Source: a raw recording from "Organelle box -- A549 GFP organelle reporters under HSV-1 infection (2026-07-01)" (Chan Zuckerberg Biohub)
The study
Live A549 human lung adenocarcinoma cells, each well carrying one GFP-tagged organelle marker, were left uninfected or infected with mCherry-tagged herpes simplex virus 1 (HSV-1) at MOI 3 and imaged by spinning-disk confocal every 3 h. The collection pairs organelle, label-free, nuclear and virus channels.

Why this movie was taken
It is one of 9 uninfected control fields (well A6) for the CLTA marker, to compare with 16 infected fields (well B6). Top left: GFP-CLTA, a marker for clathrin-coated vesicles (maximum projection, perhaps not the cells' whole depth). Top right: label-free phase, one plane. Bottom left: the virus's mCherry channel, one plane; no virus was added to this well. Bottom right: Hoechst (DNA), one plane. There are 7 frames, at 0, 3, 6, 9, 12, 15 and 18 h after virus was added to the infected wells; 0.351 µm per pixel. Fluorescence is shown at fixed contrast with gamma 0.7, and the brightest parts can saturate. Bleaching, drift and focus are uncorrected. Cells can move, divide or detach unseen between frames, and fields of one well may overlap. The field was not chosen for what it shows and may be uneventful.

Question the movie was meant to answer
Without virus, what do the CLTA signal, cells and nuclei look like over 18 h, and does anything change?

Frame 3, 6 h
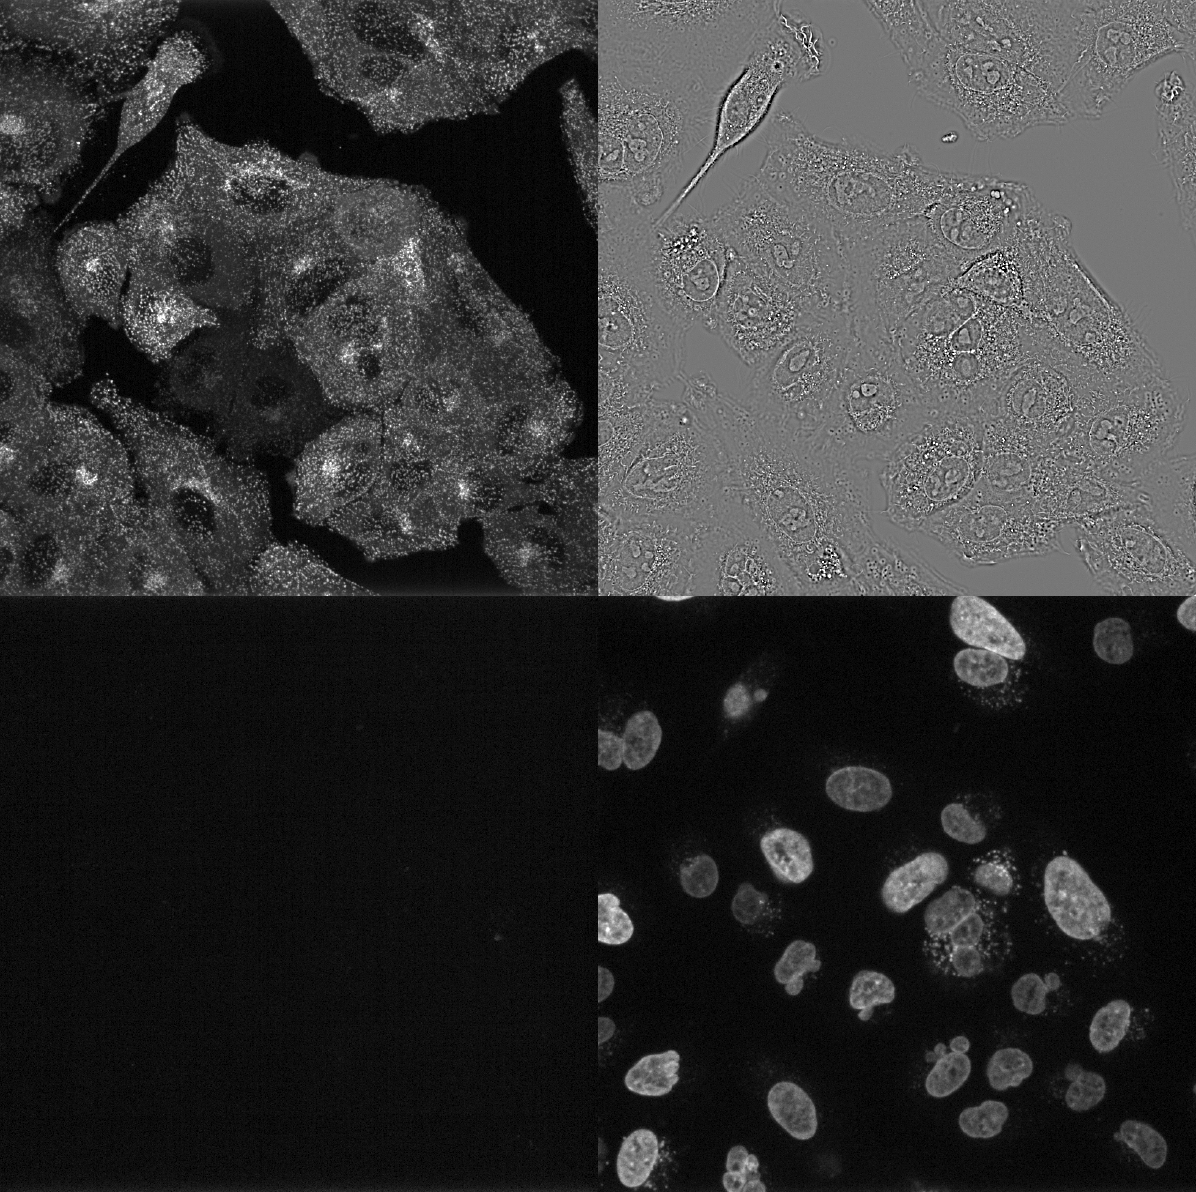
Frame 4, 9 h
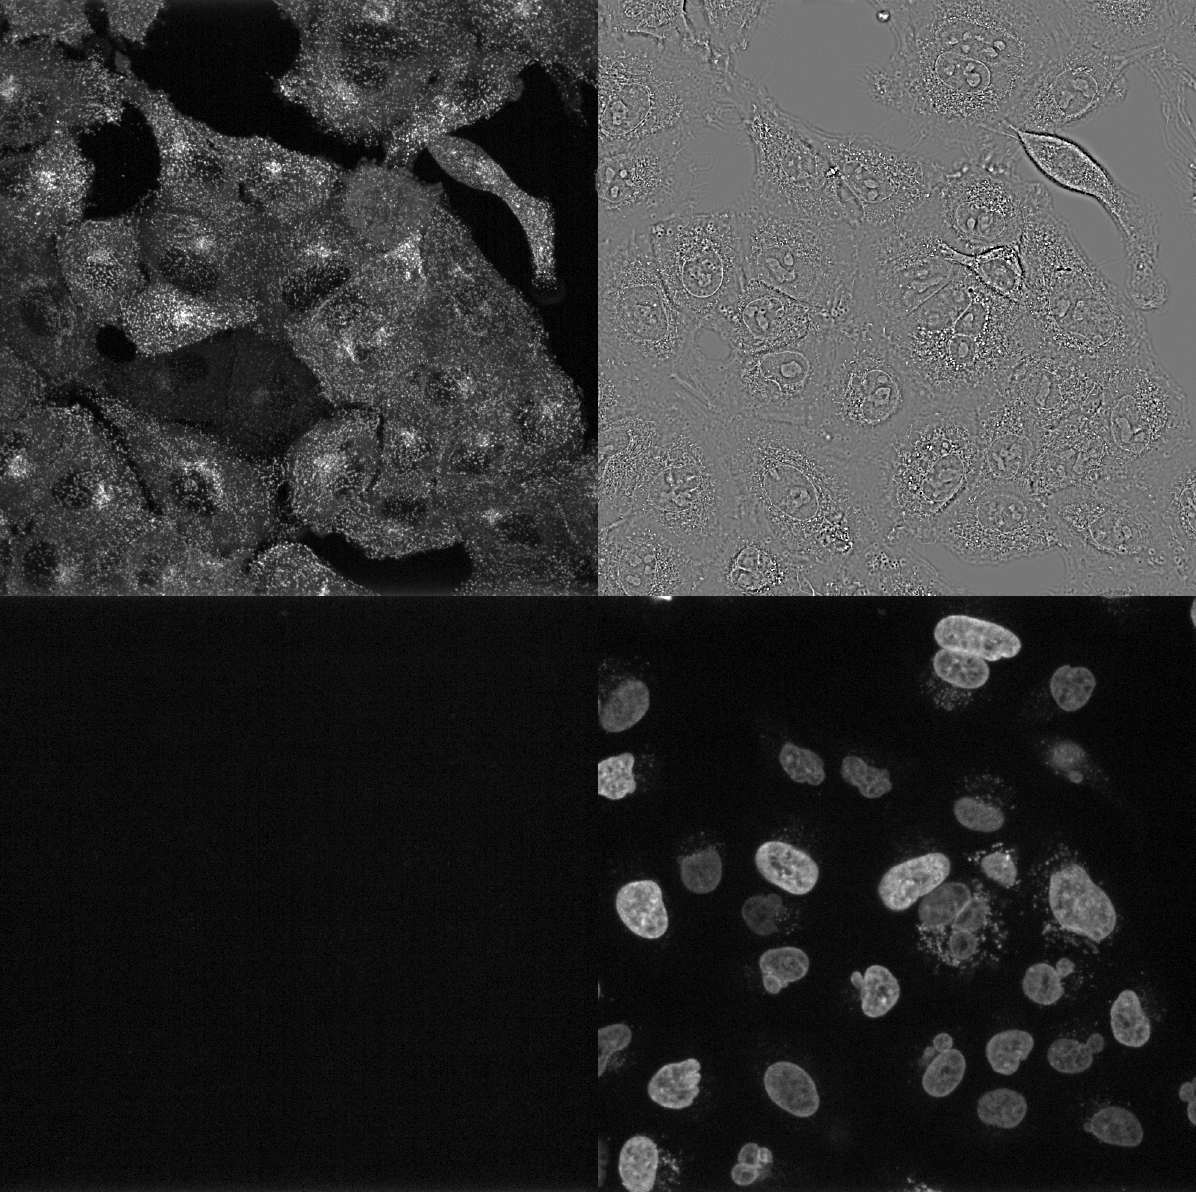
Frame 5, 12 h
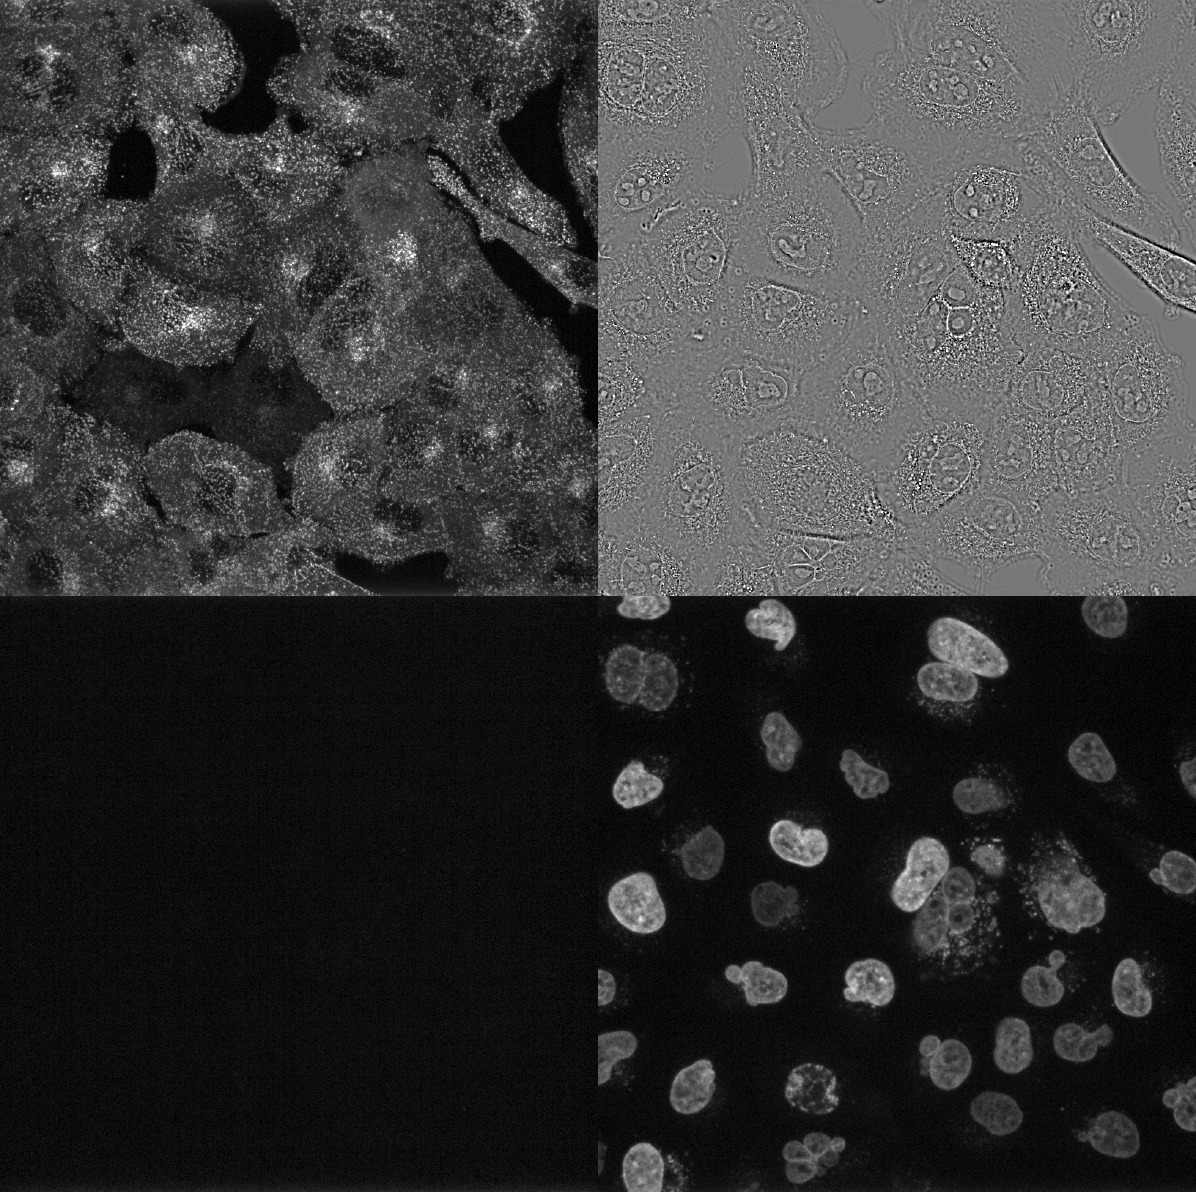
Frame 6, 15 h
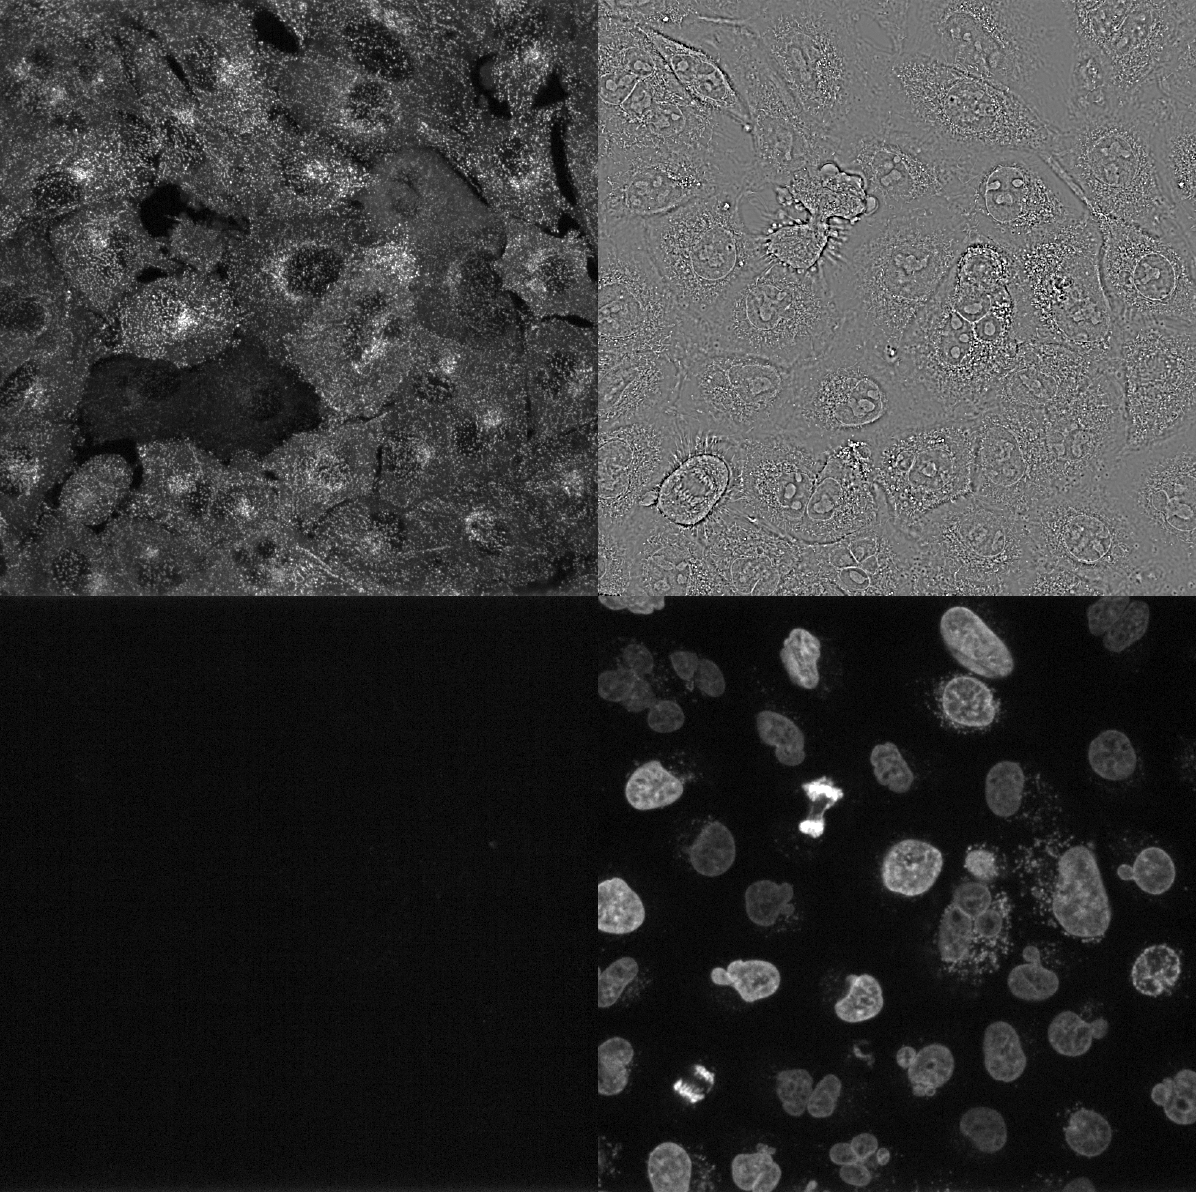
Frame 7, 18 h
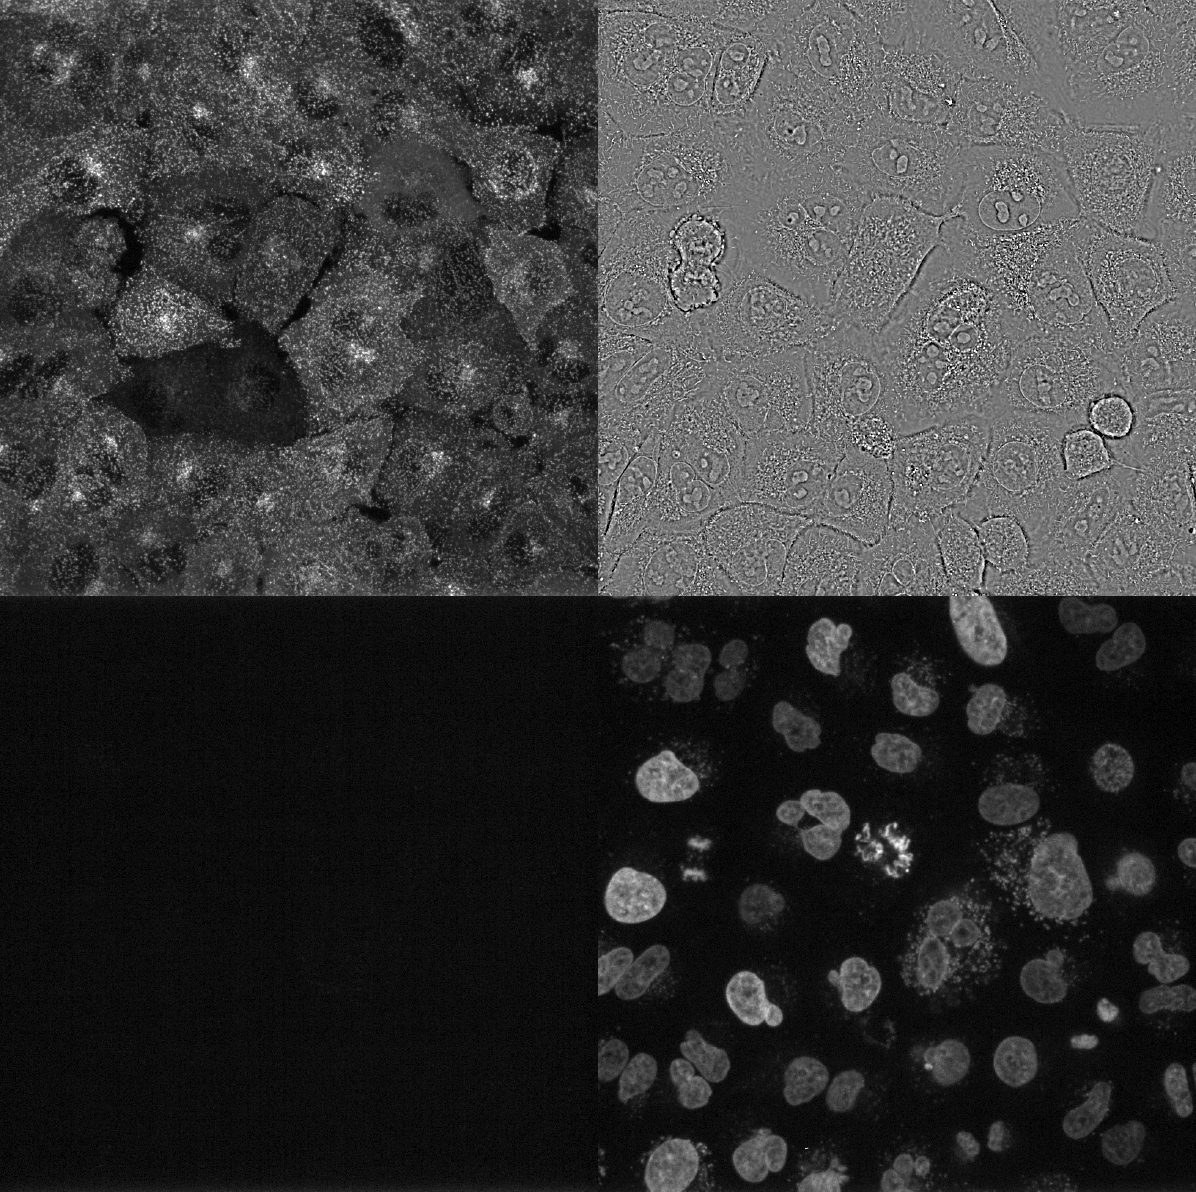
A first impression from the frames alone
A binucleate cell is replaced within 3 h by about six small, dim nuclei that persist. Seen: two large apposed nuclei at 12 h give way at 15 h to about six small, dim nuclei, and a similar cluster remains at 18 h. The notes report total Hoechst signal close to that of the original pair. Inference: a binucleate cell entered mitosis with extra centrosomes and divided in a multipolar way or re-formed several nuclei. It could be the next step after a failed cytokinesis like the one in this movie. The mitosis was not seen, and cells could have entered from outside the field.

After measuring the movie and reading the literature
Two-nucleus cell gives way to six nuclei
In an uninfected lung-cancer culture, one cell with two nuclei was replaced within three hours by six smaller, dimmer nuclei in at least two cells, probably after an abnormal division that the 3-hour frame spacing missed.

What is untested comes first. No mitosis, spindle pole or centrosome was seen, DNA per nucleus cannot be measured from one plane, and no overlapping field was available to exclude entry across the edge. The finding is one event in one field.

The observation itself holds. At 12 h a cell at the left edge has two large touching nuclei. At 15 h they are gone, and six smaller, dimmer nuclei lie there; all six persist at 18 h with nucleoli and outlines in phase as well as Hoechst. Nuclear area falls from 245-284 to 86-152 µm² and mean intensity from about 113 to 61-77, more than the field dims. Summed signal is 0.87 and then 0.95 of the pair's, stable to threshold, but this is only compatible with conserved DNA.

An unseen abnormal mitosis is the best explanation, about 75%. In the same field and interval a condensed nucleus became two flat nuclei with no captured anaphase, and in a sister field newly divided nuclei dimmed by about 40%. So both the timing and the dimness have a precedent, in two controls.

A further test narrowed my reading. A boundary separates the right-hand two nuclei from the other four. Between the left and middle pairs at 18 h, phase contrast is no greater than inside a pair (48-53 against 49-58; 63-105 across the visible boundary). The picture is four nuclei plus two, not three binucleate cells. The right two also carry about half the signal of each of the left four, which suits an unequal division or a separate cell that migrated in; that cell is spindle-shaped at 15 h, like motile cells in this field. I give this mixed case 20%.

Migration of the whole group is less likely. The parent would need about 30 µm. Strict matching found at most 10.4 µm, but it penalises distance; looser matching allows one of 28 nuclei at 36 µm. Trackable neighbours at the left edge do not flow out of the field. Against prophase at 12 h, the chromatin texture was only modestly above the field.

None of five other movies showed such an event by eye. The record reports no results. The nearest paper, PMC4891019, filmed multinucleated lung-cancer and epithelial cells entering multipolar mitosis with re-fusion into fewer, multinucleated daughters under asbestos. What remains is one probable case of that known kind in an untreated A549 culture.

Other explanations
1. Mixed: the left four nuclei come from the parent and the right-hand binucleate cell migrated in, about 20%. For: at 15 h it is spindle-shaped and phase-bright like motile cells that cross this field; its nuclei differ in size. Against: similarly low brightness, adjacent position; no binucleate spindle cell is seen nearby at 12 h.
2. Whole group migrated in and parent moved out, about 10%. The parent needs about 30 µm leftward. Strict matching gave a maximum of 10.4 µm (n=26), but that matching penalises distance; looser matching gave 18.7 µm, or one of 28 nuclei at 36 µm. Trackable near neighbours at the left edge moved under 7 µm and none clearly leftward (at most -3.2 µm).
3. Nuclear fragmentation or lobulation without mitosis, about 10%, for the four nuclei in one cell; lobed nuclei are common here. It does not explain the separate right cell unless combined with 1.
4. Apoptosis under 2%: nucleoli and envelopes persist.
5. Imaging artefact under 3%.
(2 and 3 overlap with unknowns in 1; probabilities are judgements.)

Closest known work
Nearest: PMC4891019 (opened, passages). In asbestos-treated RPE-1 and LC-HK2 lung-cancer cells, multinucleated cells enter multipolar mitosis and new cells re-fuse, giving fewer, multinucleated daughters (Fig. 3 C, E, F captions would show this kind of event). Same: multinucleate parent, fewer cells than nuclei. Differs: fibre treatment, other lines, mitosis actually filmed. Left as new: only one probable case in an untreated, GFP-CLTA A549 culture.
PMC5355243 (opened): binucleated HBEC and MeT5A cells divide tripolarly; incomplete multipolar mitosis can give binucleated daughters.
PMC3208627 (opened): binucleate cancer cells mostly enter mitosis; multipolarity depends on p53.
PMC6721694 (opened): polyploid cells divide multipolarly after heat.
PMC6199859 (opened): polynucleated A549 under staurosporine, not in untreated cultures; not a division study.
PMC13325660 (opened): spontaneous tripolar mitosis, MCF10A.
PMC11287020 (opened): multipolar versus clustered mitosis after genome doubling.

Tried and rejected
Three binucleate daughters: preferred at first, dropped after the phase boundary test. Field overlap: cross-correlation found no convincing offset (phase at most 0.084), while a synthetic shifted copy of the field itself was recovered; that control is easier than a real overlap. Bleaching and saturation rejected. Prophase at 12 h not shown. Conservation of DNA from a single plane not accepted. CLTA perinuclear spots too ambiguous to count cells.
Processing: the GFP panel is a maximum projection and was not used for counting. Hoechst and phase are single planes; a focal shift could hide or split lobes and change brightness, but cannot easily make six nucleolus-bearing outlines in both channels at two times. Resizing and gamma 0.7 could blur borders, so a missing boundary is not proof of one cell; the 3 h sampling is what hides the mitosis.

